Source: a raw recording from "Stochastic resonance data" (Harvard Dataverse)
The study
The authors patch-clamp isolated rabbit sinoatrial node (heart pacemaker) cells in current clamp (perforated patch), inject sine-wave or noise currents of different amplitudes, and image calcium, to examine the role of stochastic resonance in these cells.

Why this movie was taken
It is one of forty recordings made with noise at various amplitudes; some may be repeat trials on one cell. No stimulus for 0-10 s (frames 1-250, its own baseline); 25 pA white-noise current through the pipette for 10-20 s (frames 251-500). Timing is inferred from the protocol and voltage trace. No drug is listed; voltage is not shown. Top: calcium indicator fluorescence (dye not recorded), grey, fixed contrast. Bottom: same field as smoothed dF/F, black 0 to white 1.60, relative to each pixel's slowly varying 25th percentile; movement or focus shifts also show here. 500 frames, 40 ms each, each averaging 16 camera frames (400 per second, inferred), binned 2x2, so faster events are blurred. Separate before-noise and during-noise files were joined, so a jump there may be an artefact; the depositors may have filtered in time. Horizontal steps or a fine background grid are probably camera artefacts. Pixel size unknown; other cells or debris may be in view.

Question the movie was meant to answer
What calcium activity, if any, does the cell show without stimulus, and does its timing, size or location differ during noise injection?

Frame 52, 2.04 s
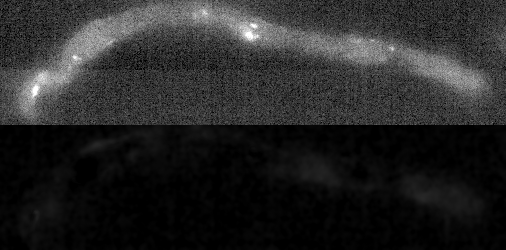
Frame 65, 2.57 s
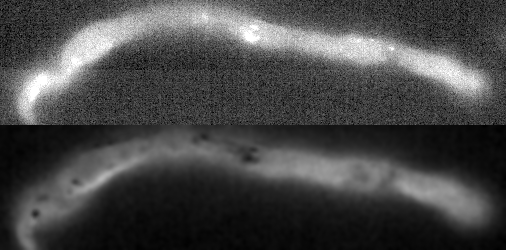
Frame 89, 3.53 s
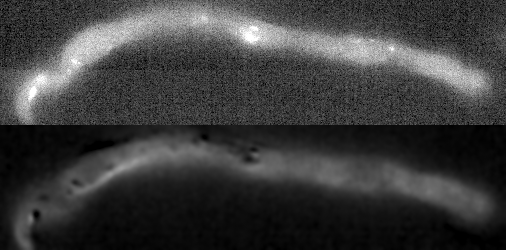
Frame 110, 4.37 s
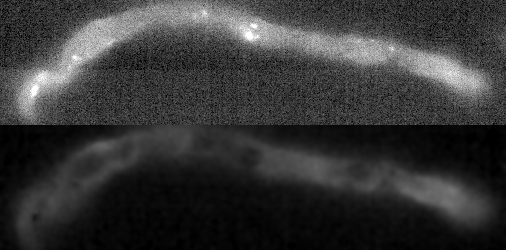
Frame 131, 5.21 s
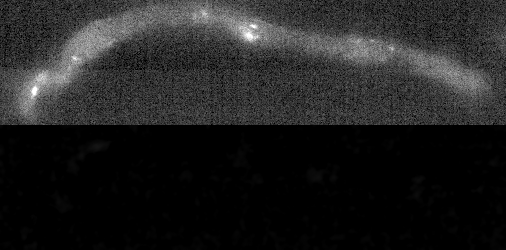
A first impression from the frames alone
Large-small alternation of the calcium transient that waxes, fades and returns without stimulation. Seen: from 0.64 to 3.5 s the mean dF/F peaks run small, large, small, large (about 0.5-0.6 against 0.9-1.0). The pattern fades to near-equal beats at 5.3-6.2 s (0.67, 0.71, 0.74), sags over three beats (0.72, 0.67, 0.54), then returns as 0.92 followed by 0.54 (8.07, 8.55 s). Beat spacing stays at 0.44-0.50 s. Known: slow recovery of store release after a large beat can produce alternation in other cardiac cells. Inference: the cell may sit close to an alternans instability, with random local release switching the alternation on and off. The background does not predict this, and the earlier notes found much steadier baseline beats in three other recordings from the deposit. Movement exaggerates the swings in the arch.

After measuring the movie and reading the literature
Pacemaker cell's big beats are followed by small
In one spontaneously beating rabbit pacemaker cell, each of the four largest calcium pulses before stimulation was followed by a clearly smaller one although the rhythm stayed nearly even, a pattern not clearly seen before stimulation in three other recordings.

A pacemaker cell empties and refills its calcium store at every beat. If refilling, or recovery of the release channels, is incomplete, a large release is followed by a small one. In paced atrial and ventricular cells this is calcium alternans. The question was whether this sinoatrial cell shows it while beating on its own.

The tests that would name a cause, voltage and store content, cannot be run here. Three results count against the finding. The tip is weak (peak r = -0.11, area r = -0.45). Strict even-odd alternation is not significant. Measuring each beat from its own floor exaggerates the effect, since the floor is higher after a large beat; with it included the slope falls from -0.62 to -0.48.

What remains is still more than independent scatter. Over the first 10 s, 14 of 20 successive beats lie on opposite sides of the mean, and 4 of 4 beats of at least 1.25 times the mean are followed by one of 0.86 or less. Beat areas correlate at r = -0.74 (p = 0.0002), with intervals at 0.463 s, SD 0.015 s. The arch moves up to 16 px on large beats, inflating its swings. Summed over full field height, the right half keeps r = -0.59 (p = 0.003). Large beats are 1.26 times brighter during the upstroke, before much displacement, and brighter at 200-280 ms, after return. Contraction alternates too. Frame averaging explains at most 14% of variance.

The return-map slope is -0.62 to -0.75, and the preceding interval does not predict baseline beat size. A slope short of -1 describes a damped tendency. Simulating it gives similar waxing and fading; shuffled beats fail only on the strongest alternation. So a damped alternans state is supported, while the idea that local releases switch it on and off is not needed. Pre-beat local signals follow the previous beat about as well as they predict the next.

The pattern continues during noise (16 of 20 pairs) with larger scatter. None of three other recordings beating at baseline clearly shows it; 616 has a weaker version during noise, while 603 and 618 do not. The claim is therefore about one cell.

The source preprint does not treat transient-size alternation in the passages read; its supplements were not seen. The nearest paper opened reports pacing-induced alternans in rabbit atrial cells at similar rates. What is left as new is an intermittent, damped form in a spontaneously firing sinoatrial cell, mechanism untested.

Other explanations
1. Voltage-driven alternation (action-potential duration or L-type current alternates and calcium follows). FOR: all regions alternate in phase. AGAINST: intervals do not track size, which does not exclude it. 25-30%; the deposited voltage trace would decide.

2. Incomplete decay plus per-beat baseline subtraction: a large beat has not fully decayed, so the next is measured from a higher floor. FOR: r = +0.60 between the previous beat and diastolic level, -0.62 between that level and the next beat; slope drops to -0.48. AGAINST: unsubtracted dF/F peaks and contraction also alternate. A contributor; about 10% as the whole explanation.

3. Movement or focus alone. FOR: largest in the moving arch; tip weak; effect gone in two blocks when displacement is regressed out. AGAINST: difference before displacement and after return; alternating contraction is not an optical artefact. About 7%.

4. Sampling alias (beats about 11.6 frames apart). AGAINST: phase explains 4-14%. Under 3%.

5. Diastolic local release switching alternation on and off (the first reader's inference). FOR: pre-beat local contrast correlates -0.41 with beat size (-0.48 during noise). AGAINST: it correlates +0.42 with the preceding beat, and is -0.24 just before onset. Not needed; about 15%, may coexist.

6. Independent random beat sizes. AGAINST: shuffle p = 0.003 or less on beat area, whole field and right half; FOR: even-odd and reversal tests not significant. About 3%.

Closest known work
NEAREST: PMC9855423 (opened by keyword): rabbit atrial myocytes, calcium-transient alternans induced by pacing at 1.6-2.5 Hz, with release refractoriness as a major contributor. Same: large-small transients, close to the 2.1 Hz here. Differs: driven pacing at room temperature, stable alternans, atrial cells. Left as new: an intermittent, damped form in one spontaneously firing sinoatrial cell.

PMC3695077 (opened by keyword): rabbit sinoatrial cells, fast 2D calcium imaging, beat-to-beat variation. Same cell type and method. Differs: concerns timing and cycle length; no match for alternans.

PMC4062511 (opened by keyword): guinea pig sinoatrial cycle-length variability; no match for alternans.

PMC5500000 (opened by keyword): tracking of contracting sinoatrial cells; no alternans passage returned.

PMC4313601 (opened by keyword): rabbit sinoatrial calcium cycling in heart failure; only 'Alternatively' matched.

PMC4353302 (opened by keyword): no match. PMC4337365 (opened by keyword): review; only heart-rate alternation in the abstract.

PMC11466891 (opened by keyword): damped categories of paced action-potential alternans in rabbit ventricle.

PMC3563653 (abstract only): model linking alternans to release-channel refractoriness.

PMC6402562 (dysrhythmic sinoatrial cells) could not be opened: untested lead.

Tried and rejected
Movement as sole cause (disfavoured by before-movement and after-return fluorescence, a check, though tip and 350-400 remain unclear). Sampling alias. Saturation. Interval-driven filling: no correlation. On/off switching: not needed, a damped noise-driven simulation suffices. Diastolic local release as trigger: inconclusive. Confinement to the unstimulated epoch: rejected. Width alternation: r = -0.03. Generality: not clearly seen at baseline in the three other beating recordings. Projection, averaging or excerpting: each frame averages 16 camera frames and the display is contrast-scaled; phase regression and 3.7% maximum saturation argue against this producing the pattern, and every frame was used. The before/during join is at 10 s, outside frames 17-223. Possible temporal filtering by the depositors was not tested. Literature searched with ten queries.

